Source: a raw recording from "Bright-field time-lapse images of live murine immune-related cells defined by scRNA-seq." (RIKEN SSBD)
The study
Single live mouse cells were filmed without labels, then isolated by an automated cell picker and profiled by single-cell RNA sequencing, which gave each cell its type. One set covers three cell lines (T cell, leukemia, hematopoietic progenitor), the other primary blood mononuclear cells.

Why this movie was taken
It is one of many recordings pairing a cell's bright-field appearance over time with its sequencing-defined type; it was not chosen for a particular event. This cell was assigned to the T cell line; the lines were apparently imaged as a mixture (inferred from the file name). Nikon Ti2-E, 20x objective, greyscale transmitted light, one focal plane. There is no reporter: brightness is optical contrast and depends on focus. 30 frames, 1 min apart, 0 to 29 min. The field is a 32 x 32 µm crop, enlarged 4x to 0.08 µm per pixel (original 0.32 µm), so enlargement adds no detail. Contrast is fixed; no frames were dropped or averaged. The crop appears re-centred on the cell in each frame (inferred), so travel across the dish cannot be read. No treatment, stimulus or control is recorded; medium, temperature and substrate are unknown.

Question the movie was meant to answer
What do the shape, outline and internal bright-field texture of this cell look like over 29 min, and do they change?

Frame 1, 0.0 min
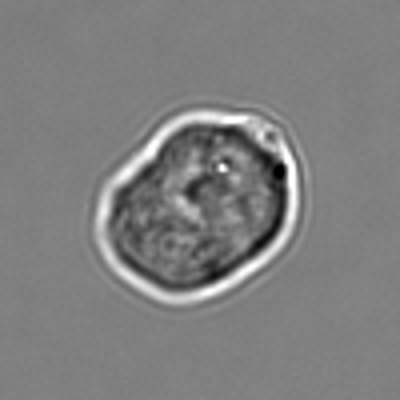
This is a single mouse T-line lymphocyte, a cell type that in culture normally grows in suspension or only weakly attached. Its shape reflects a contest between the actomyosin cortex under the membrane, which pulls the cell round, and local actin polymerisation or pressure-driven blebbing, which pushes the surface out. Inside, a large nucleus usually leaves limited room for mitochondria, vesicles and lipid droplets. With no label or stimulus, the movie asks how far this unperturbed outline and texture fluctuate in half an hour, as the visible counterpart of a sequencing-defined identity.

The cell now appears intact, with a continuous, sharply refracting edge and a heterogeneous interior. It measures roughly 12 by 14 µm, well above a resting primary T cell (about 6–7 µm) and in keeping with a growing line. It is not a relaxed sphere: one flank is shallowly indented, and at one corner a small, paler pocket bulges beyond the dark cell margin, probably a bleb or small ruffle. A very dark body sits at the cortex beside it, and a highly refractile granule lies deeper, perhaps a lipid droplet or dense vesicle. The curved dark feature near the centre could be a nuclear fold or nucleolus, but no nuclear boundary is clear. One frame cannot show whether the cell is motile.

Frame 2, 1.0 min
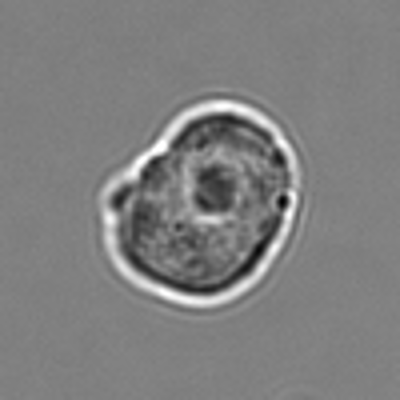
Within a minute the T cell has remodelled its surface at two sites, so its cortex is active even without a recorded stimulus. The pale pocket is no longer distinct: the margin there is smooth and rounded, and a faint curved band runs just inside it. Cytoplasm may have filled the pocket, leaving remnants of the old cortex beneath. On the opposite shoulder the cell has put out a small, dark-filled bulge, and the flank beside it is more sharply notched. Blebs in other cells form in seconds and retract over a minute or two, so local cortical weakening under actomyosin pressure fits; small actin ruffles remain possible.

Inside, a rounded dark body about 3–4 µm wide has replaced the curved central feature, perhaps a prominent nucleolus or a nuclear lobe, and the refractile granule is gone from view. A dark cortical body now lies about 2.5 µm farther along the edge, if it is the same one. The cell probably rolled or shifted through focus, so these internal changes need not be true reorganisation.

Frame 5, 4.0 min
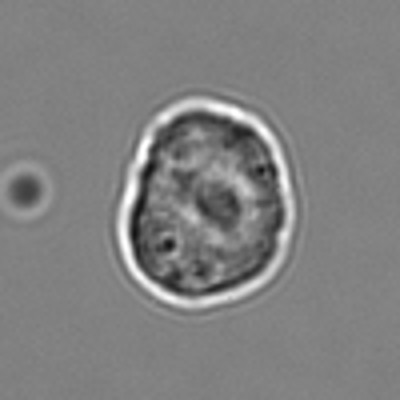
The T cell's cortex first notches one flank and then lets it relax, so the surface activity includes larger changes of shape as well as small bulges. By 2 min the dark-filled bulge is no longer distinct, the neighbouring notch has deepened to about 0.9 µm and the opposite flank has straightened, so the pinch is largely one-sided rather than a true waist. At 3 min the margin is lumpy. A faint crescent just outside it is probably not a bleb but a free particle drifting past: the particle lies in clear medium at 2 and 4 min, and the crescent sits on the path between. By 4 min the cell is a smoother egg, about 12 by 15 µm. Its projected size is little changed, so the cell has mainly redistributed its contents. Local actomyosin contraction followed by relaxation fits, although rolling could also change the profile. The notch opened again, which argues against cytokinesis.

The central dark body pales into a ring, blurs, then returns, suggesting one persistent structure, perhaps a nucleolus or nuclear lobe, passing through focus. A dark, halo-ringed granule now lies deeper, possibly a lipid droplet or dense vesicle; I cannot match it to the earlier granule.

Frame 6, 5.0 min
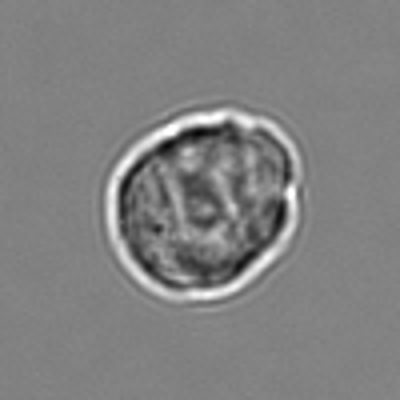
The T cell pushes out a broad lobe at one end, so its surface activity now extends beyond small blebs. The lobe is about 7 µm across its base and is set off by a sharp notch on each side. The dark cortical rim is much thinner along its curve than on the adjoining flank. A patch of membrane yielding to cytoplasm squeezed by cortical tension fits this, with the notches marking firmer cortex; an actin-driven protrusion would look similar. The body still measures about 12 by 14.5 µm, but its long axis now points through the lobe, so the cell has reshaped or turned without clear swelling. Whether this is polarisation for crawling is not yet known.

Inside, the central dark body is again a pale-centred ring, supporting the earlier focus explanation. Two pale streaks about 4 µm long now flank it, perhaps nuclear folds or elongated mitochondria. A fainter dark granule sits about 1.5 µm from the halo-ringed one's earlier position and may be the same one, out of focus.

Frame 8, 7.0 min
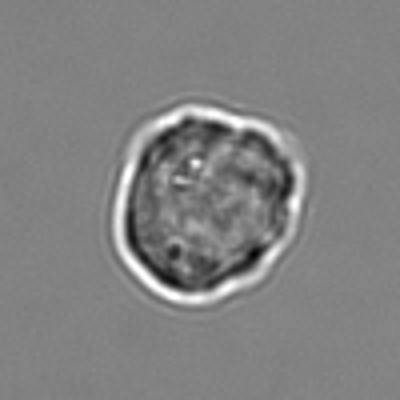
The T cell enlarges its lobe and then takes it back in, so this end did not become a lasting leading edge. At 6 min the lobe spans about 9 µm between notches, one now deep and sharp, and the cell has stretched to roughly 12 by 15.5 µm. By 7 min it is rounder, about 13 by 14 µm, with a scalloped margin where the lobe was. A thicker dark rim there fits cortex rebuilding and actomyosin drawing a bleb back, although an actin-driven lobe that collapsed would look similar.

From 5 to 6 min the notches shift around the margin while the dark granule moves little, and the other way, so simple in-plane rotation is unlikely; the weak zone of cortex probably spread or moved. Two refractile bodies, possibly lipid droplets or vesicles, appear at 6 min. From 6 to 7 min they keep their spacing of about 1.7 µm and shift about 1 µm together with the granule, so the interior stays coherent as the margin changes. The granule's halo returns, supporting its identity with the 4-min one. The central ring and streaks are no longer distinct, probably out of focus.

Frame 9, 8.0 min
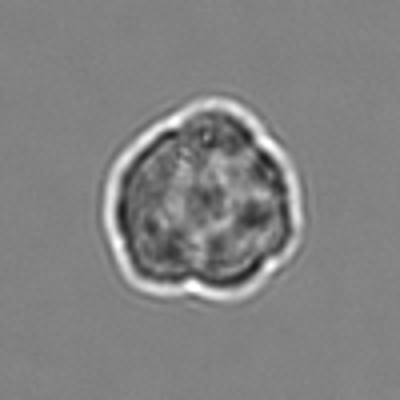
The T cell opens another lobe on a different stretch of margin, so its weak cortical sites keep changing and no stable front has formed. The lobe is about 7 µm across between its notches, and the dark rim is faint over its apex and one shoulder, as in the 5-min lobe. The two refractile bodies shift outward by 1–2 µm, the leading one now inside the lobe, while the probable dark granule keeps its distance from the cell centre. That suggests cytoplasm carrying organelles into the lobe, driven by pressure, although actin-driven extension could also carry them.

The granule and two notches shift the same way around the cell by roughly 25–30°, so it probably also turned in plane this minute. The notch opposite the lobe sharpens, but the body stays about 14 µm across without an encircling waist, arguing for local cortical contraction rather than division. Several dark patches appear inside, probably nuclear or cytoplasmic structures brought into focus by the movement.

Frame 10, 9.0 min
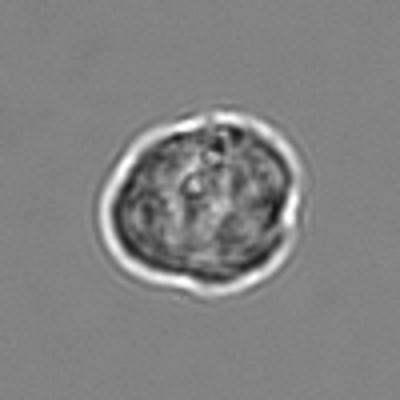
The T cell draws its newest lobe back within a minute, while folding the cortex sharply on another flank, so the cycle of yielding and recovery continues without a lasting front. The body shortens along the lobe axis from about 14 to 13 µm and measures just over 14 µm across it. Dark rim is again visible along parts of the former lobe margin, consistent with actomyosin rebuilding there and squeezing cytoplasm back.

Two refractile bodies now lie about 2 µm farther in, and if they are the earlier pair, their return supports organelles moving with the cytoplasm. The deeper one, ringed and about 2 µm wide, could be a vesicle or lipid droplet. Very dark material beneath the retracted edge may be folded cortex or dense organelles, although focus also changed.

The notch opposite the lobe has relaxed almost in place, while the side cleft lies about 20–30° from the nearest earlier notch. Simple rotation therefore cannot explain both; contraction probably shifted between cortical sites.

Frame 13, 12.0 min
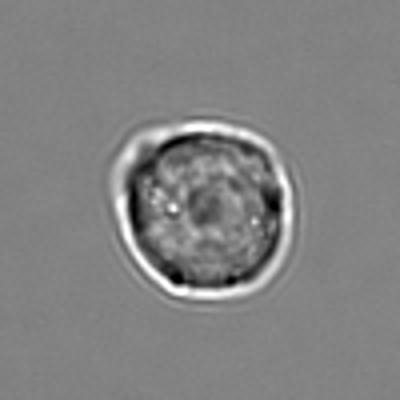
The T cell pulls itself from a stretched shape into a nearly round one while another patch of its surface starts to yield. By 10 min the side cleft has opened into a flat flank and the body measures about 15.5 by 12.5 µm. The long axis then shortens to about 14 µm and finally to about 12.5 µm outside the yielding patch, nearly equal to its width. The projected area falls by roughly a tenth from 9 min, so the cell has probably rounded up into a slightly taller form under cortical tension; tumbling or a focus shift could also contribute, and volume loss cannot be excluded.

At 11 min a stretch of margin pales beside a step in the edge. By 12 min a grey pocket about 7 µm across its base lies there, outside a dark inner band, which fits membrane lifting from the cortex as a bleb.

Small refractile granules now lie on opposite sides of a dark central body about 3–4 µm wide, like that at 1 min. A central nucleus may be confining these vesicles or droplets to the periphery. Several very dark spots at the rim may be cortical folds or dense organelles.

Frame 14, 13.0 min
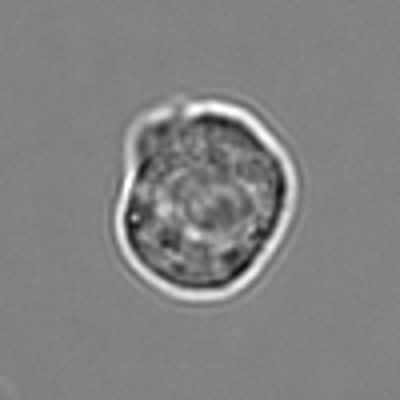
The T cell has let the yielding patch develop into a cytoplasm-filled lobe, which strengthens the case for a bleb there. The grey pocket at 12 min lay outside a dark inner band. That band has now broken down to a short remnant at one edge, and granular cytoplasm runs uninterrupted into a lobe about 6 µm across its base. A shallow notch bounds one side and a small step in the margin the other. In other blebbing cells, cytoplasm fills the detached membrane while the old cortex beneath is dismantled, which fits here; an actin-driven protrusion or a tilt through focus remains possible.

The cell lengthens from about 12.4 to 14 µm, partly undoing its rounding, while two flanks flatten opposite and beside the lobe, perhaps where cortical tension is higher.

Faint pale arcs now enclose the central dark body in an oval about 7–8 µm wide, possibly the nuclear envelope around a nucleolus. A refractile granule sits at the cortex, but I cannot match it confidently to an earlier one.

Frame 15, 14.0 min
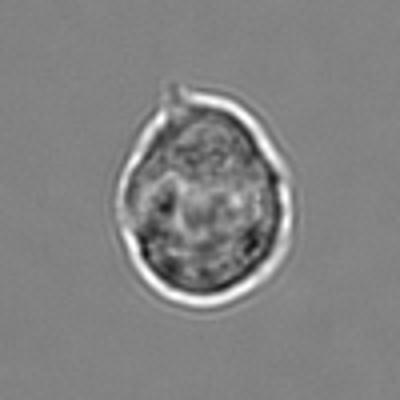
The T cell absorbs its lobe into a broader, tapered end, so this protrusion too loses its separate identity within about a minute. The notch beside it has opened into a nearly straight flank, and the remnant inner band is no longer distinct. The flank's rim is dark near the tapered end but thins and pales away from it, toward a break in the margin. Partial rebuilding of cortex under the lobe, drawing it level, fits this, although turning out of profile could hide it. The body lengthens from about 14 to 15 µm at nearly unchanged width, becoming egg-shaped.

At the tapered end, a pale stub about 1–1.5 µm long now projects where the edge had only a small step. It may be surplus membrane gathered into a fold, a small actin-based protrusion or attached material; one frame cannot show a lasting pole. Small breaks in the margin on both flanks may mark new weak cortical sites.

Inside, the oval arcs and cortical granule are no longer distinct, while a dark spot appears under a peaked pale band. A shift through focus or rolling probably contributes, which leaves the nuclear-envelope reading unconfirmed.

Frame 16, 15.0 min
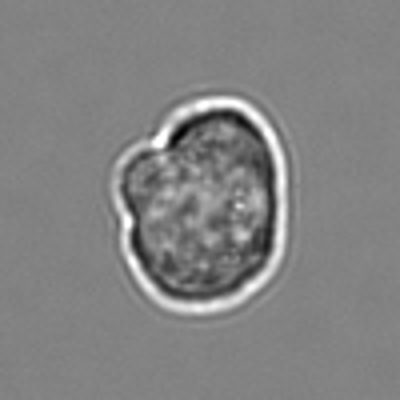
The T cell pushes a new lobe from the flank that was nearly straight a minute ago, including the stretch where its rim was thinnest, so cortical yielding has shifted along this flank rather than building on the tapered end. The lobe spans about 7 µm between two notches and bulges roughly 2 µm. Its rim is thinner and paler than the very dark cortex on the adjoining shoulder, and granular cytoplasm runs into it without an inner band. A bleb already filled between frames fits this, and an incompletely rebuilt cortex may have favoured the site, though an actin-driven lobe is also possible.

Of the two margin breaks at 14 min, one now coincides with the lobe's lower notch, at the end of the thin-rimmed stretch, and the other has smoothed into a straight flank. The breaks themselves were therefore poor markers of weak sites; the first may have been a developing fold. The pale stub is gone, which argues against a lasting pole. It may have been absorbed or shed, or rotated out of view.

The body remains about 15 µm long, without clear swelling. A bright granule persists near the opposite flank, while the dark spot and peaked band disappear, probably through rolling or focus.

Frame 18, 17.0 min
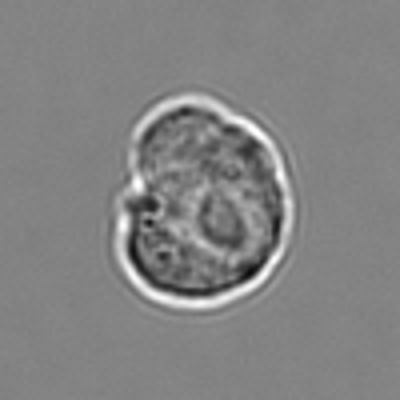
The T cell yields along the shoulder next to its last lobe, and the sequence again looks like a bleb filling. By 16 min the earlier lobe has merged into the margin and a grey pocket covers the shoulder outside a curved dark band. By 17 min the band is gone and granular cytoplasm fills a lobe about 8–9 µm across, between a sharp cleft and a shallow step. This repeats the 12–13 min sequence, favouring membrane detachment followed by loss of the old cortex, although tilting could mimic it. The shoulder had a very dark rim at 15 min, so such a rim does not reliably mark lasting firm cortex.

A probable dark granule near the opposite end stays within about 1 µm, arguing against much in-plane rotation. Dark bodies gather beneath the cleft, perhaps folded cortex or dense vesicles. The cell stays about 15 µm long.

Pale arcs return at 16 min around a central dark body, which becomes a ring about 3.5 by 4.5 µm by 17 min. This supports a nucleus with a large nucleolus, still unconfirmed.

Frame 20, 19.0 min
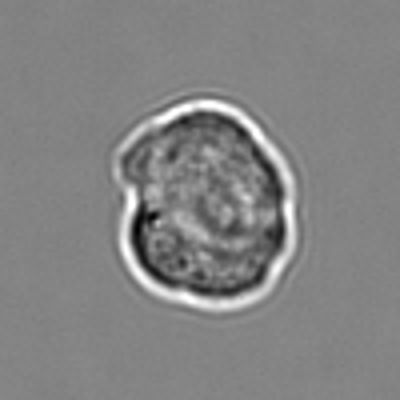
The T cell takes in most of its newest lobe within two minutes, but the part beside the cleft stays soft and bulges separately. The yielding stretch narrows from about 8–9 µm to 6 µm at 18 min, then to a 5 µm pocket. Dark rim now lines much of the former lobe, so cortex has probably rebuilt from the step side toward the cleft. A dark band reappears inside the lobe at 18 min, and a fainter one lies in the pocket at 19 min, so this may be a secondary bleb off fresh cortex rather than just a remnant.

The cleft relaxes only partly, from about 1.5 µm deep to a broader notch about 1 µm deep, while a very dark body beneath it persists within about 1–1.5 µm. That favours a dense vesicle or droplet over folded cortex as I suggested earlier. A new indentation forms on the opposite lower flank, so contraction is still shifting.

The central ring holds position and size at 18 min, then blurs, while a pale arc beside it persists. This modestly strengthens the nuclear reading.

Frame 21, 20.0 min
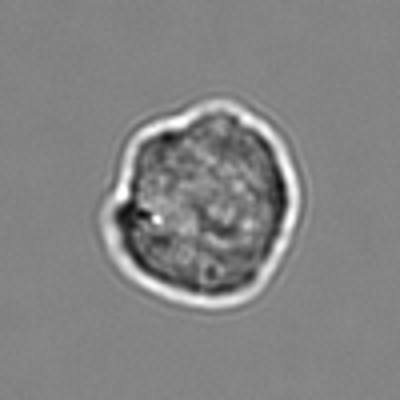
The T cell finishes taking in the soft pocket beside the cleft while another patch yields at the adjacent end of the cell. The former pocket is now a flattened flank with a thin, continuous dark rim, consistent with rebuilt cortex drawing it level. The new lobe, about 5 µm across, lies between a shallow dip and a small step. Its rim is thin where a dark rim with a faint inner band lay at 19 min, so another bleb filling between frames is plausible, though an actin-driven lobe also fits.

Across the cleft, the opposite lip now bulges outward about 1 µm over a very dark wedge, perhaps compressed or folded cortex. The lower-flank indentation has largely relaxed. The dark body by the cleft stays within about 1 µm, and its bright partner brightens nearly in place, so the pair may be one refractile granule changing focus.

The central ring also keeps its place, arguing against in-plane rotation and supporting a stable nuclear region beneath shifting cortex. Cell length remains about 15 µm.

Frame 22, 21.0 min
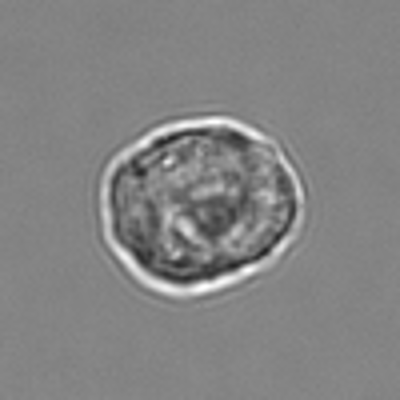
The T cell smooths its margin into a compact oval, and its long axis swings by nearly a right angle, probably through a combination of turning and active reshaping. The cleft and bulging lip are gone, and dark rim runs along most of the edge, as expected if cortical tension has drawn slack membrane taut. A thin-rimmed, pale shoulder remains beside the upper end; it could be the last lobe carried round and partly absorbed, or a new weak site.

The bright granule, if it is the same one, has moved almost 5 µm around the cell at a steady 4 µm or so from its centre. It turned the same way as the pale shoulder, favouring rotation. The central dark body hardly moves, however, so a rigid in-plane turn cannot explain everything; tumbling or independent granule transport may contribute. The cell is still about 15 µm long but narrows from nearly 14 to 12.5 µm, which tilt could explain without volume loss.

Short pale bars now flank the dark body, resembling the 5-min streaks and fitting nuclear folds or perinuclear mitochondria.

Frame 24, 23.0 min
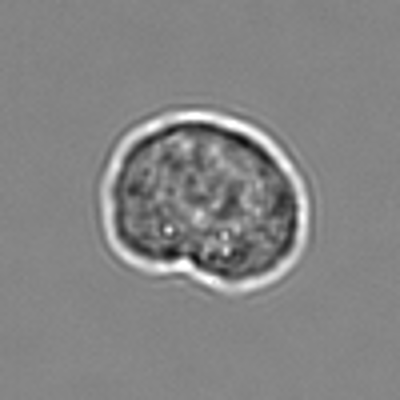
The T cell gathers its surface activity into one flank: an indentation there narrows into a sharp contractile fold while the rest of the margin rounds into a smooth dome. The pale shoulder from 21 min has regained dark rim by 22 min, consistent with cortex rebuilding beneath it. A broad indentation appears on the lower flank that minute, with a small pale bulge beside another notch at one end. By 23 min the bulge is absorbed and the indentation has become a narrow cleft between dark lips, still about 0.9 µm deep. The opposite margin stays convex and the cell remains about 15 µm long, so local cortical contraction fits better than a division waist.

The probable bright granule turns back on its last move, travelling about 4 µm and then 2 µm around the interior, so the turn at 21 min was not the start of steady rotation. From 22 to 23 min the cleft shifts about 25° the other way. Rigid in-plane rotation cannot explain both; cytoplasmic flow or tumbling probably contributes.

The central ring holds position at 22 min, then blurs. Two refractile bodies appear near the cleft, possibly vesicles or droplets carried into focus.

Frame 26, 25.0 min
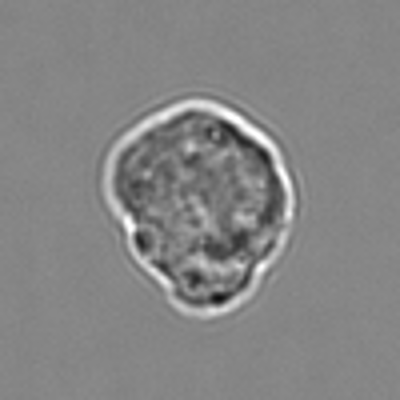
The T cell yields beside its contractile fold and fills another lobe, so the flank that was pinching inward now carries the outward bulge. At 24 min a thin pale pocket, about 5 µm across, lies outside a band of dark material next to the cleft. By 25 min granular cytoplasm occupies a lobe about 7 µm across between two notches. This repeats the 12–13 and 16–17 min sequences, again favouring a bleb, with pressure from the neighbouring contraction probably helping to fill it; tilting remains possible.

The lobe's apex already has a very dark rim, perhaps new cortex, while much of the remaining margin is paler than a minute ago, so a focus shift or tilt makes that reading uncertain. A curved dark patch lies about 4 µm inside it, which could be old cortex or dense organelles. Along the lobe axis the cell lengthens from about 13.5 to 15.5 µm, pocket included, while the smooth dome opposite becomes angular, so reshaping extends beyond the lobe. The cleft shifts and shallows, again arguing against division.

Concentric arcs surround a central dark body at 24 min, modestly supporting the nuclear reading, then disappear. The bright granules cannot be followed reliably.

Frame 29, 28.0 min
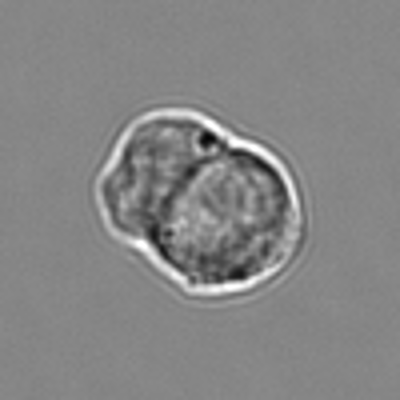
The T cell absorbs the 25-min lobe by 26 min, smoothing that end, then pinches itself across the middle into two unequal parts. Shallow notches on opposite flanks at 26 min flatten by 27 min, then deepen abruptly at 28 min, leaving a waist about 10 µm wide. A curved dark band now joins them, separating a round compartment about 10 µm across from a broader-shouldered lobe. Much of the lobe's area already belonged to the cell at 27 min and the total projected area barely changes, so actomyosin constriction forcing cytoplasm aside fits better than a wholly new bleb. The band may be folded cortex or a nuclear edge, which means such bands alone do not prove old cortex beneath a bleb. On the free side of the round compartment, a pale fringe about 4 µm long and 1 µm deep replaces dark rim, like the earlier pockets, so another patch may be yielding.

A dark granule near one notch stays within about 1.5 µm, arguing against much in-plane turning. The central ring stays in the round compartment, consistent with an uncut nucleus. With no second nuclear body evident, cytokinesis seems unlikely, but this waist is its strongest hint so far and one frame cannot exclude it.

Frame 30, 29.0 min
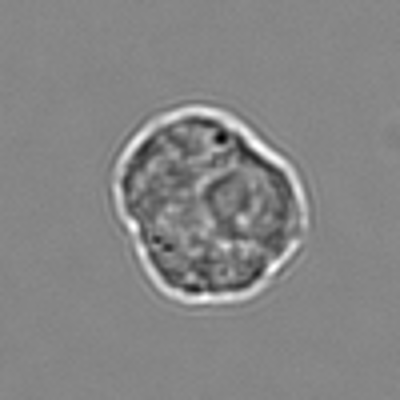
The T cell lets go of its waist within a minute, so the 28-min pinch was a transient contraction, not progressing cytokinesis. One notch opens into a nearly straight, dark-rimmed flank; the other shrinks to a small nick about 1.5 µm along the edge. The dividing band is gone, granular cytoplasm runs through its former site, and the body returns to a rounder outline about 14 µm across. The band therefore probably marked folded cortex or the constriction itself, although focus may contribute.

The dark granule and central ring stay within about 1 µm, so in-plane turning cannot explain the change. The ring sharpens to about 3.5 µm, still consistent with a nucleolus. At the far end, the pale fringe persists as a grey strip about 1 µm deep outside a dark line and stops at a step; if it is a bleb pocket, it has not visibly filled in this minute.

Over 29 min the outline changes repeatedly, while projected area stays near 142 µm² and varies by only a few per cent apart from the 12-min dip, so there is no clear swelling, nor any lasting front or completed division. Recurrent cortical contraction and probable blebbing best explain this; texture changes remain inseparable from focus and rolling.

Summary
This T-line lymphocyte's shape reflects a contest between an actomyosin cortex that pulls it round and patches that yield outward. At 0 min it was intact, about 12 by 14 µm, with one shallow indentation and a pale corner pocket. It notched one flank at 2 min and relaxed by 4 min, extended and retracted a broad lobe at 5–7 min, and opened another at 8 min that was largely withdrawn by 9 min. It became nearly round by 12 min, when its projected area was about a tenth below the mean. Pale pockets became cytoplasm-filled lobes at 12–13, 16–17 and 24–25 min, most simply explained by blebbing, though actin-driven protrusion and tilting remain possible. The margin smoothed at 21 min, a fold sharpened at 23 min, and a waist formed at 28 min and released by 29 min. Most lobes were absorbed within one to three minutes, probably as cortex rebuilt beneath them; blebs in other cells expand in 10–30 s and retract over 1–2 min [PMC4632591]. A central dark body, often ringed, recurred and may be a nucleolus. No lasting front or completed division appeared.

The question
The movie answers this partly. Shape and outline are clear: the cell is a rounded to egg-shaped body about 12–15.5 µm across, and its margin changes almost every minute through lobes, notches and one brief waist, while projected area stays near 142 µm² (127–150). The frames at 5–9, 12–17, 23–25 and 28–29 min show this best. Its texture is granular, with a few refractile granules, dark cortical patches and an intermittent central ring. Texture also changes, but one focal plane cannot separate reorganisation from rolling or focus shifts. Minute sampling misses fast events, and re-centring hides migration. One unlabelled cell cannot show whether this behaviour is typical of the T line. Another T-line cell in the set shows similar shifting lobes, but so does a progenitor-line cell, while a leukemia-line cell stays nearly round, so a restless outline alone probably does not mark T identity.

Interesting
1. Three pockets outside a dark inner band became filled lobes within a minute (12–13, 16–17, 24–25 min). The cell may detach membrane, then dismantle the old cortex, as in blebbing *Dictyostelium* [PMC5532237]. Confidence is low to moderate, because the 28-min band probably marked a constriction and a similar pale fringe at 28–29 min had not filled. Membrane and F-actin reporters imaged every few seconds, with myosin II and Arp2/3 inhibition, would separate blebs from actin-driven lobes.

2. Several lobes arose on or beside a recent lobe, fold or thin-rimmed stretch (14–15, 16–17, 19–20, 24–25 min). Local contraction, incomplete cortical repair or the inward curve of a fold may bias where the next patch yields; chemotaxing *Dictyostelium* cells bleb preferentially from concave regions [PMC5532237]. Confidence is low, since rolling confuses position. Three-dimensional imaging with a fiducial mark could compare site spacing with random placement.

3. The cell formed and released a two-sided waist within two minutes (27–29 min), while the central ring stayed in one compartment at 28 min. The 2-min pinch was mainly a notch on one flank. This suggests brief cortical contraction without division. Confidence is moderate. DNA and myosin II reporters would test it, showing whether chromosomes condense and whether myosin gathers at the waist.

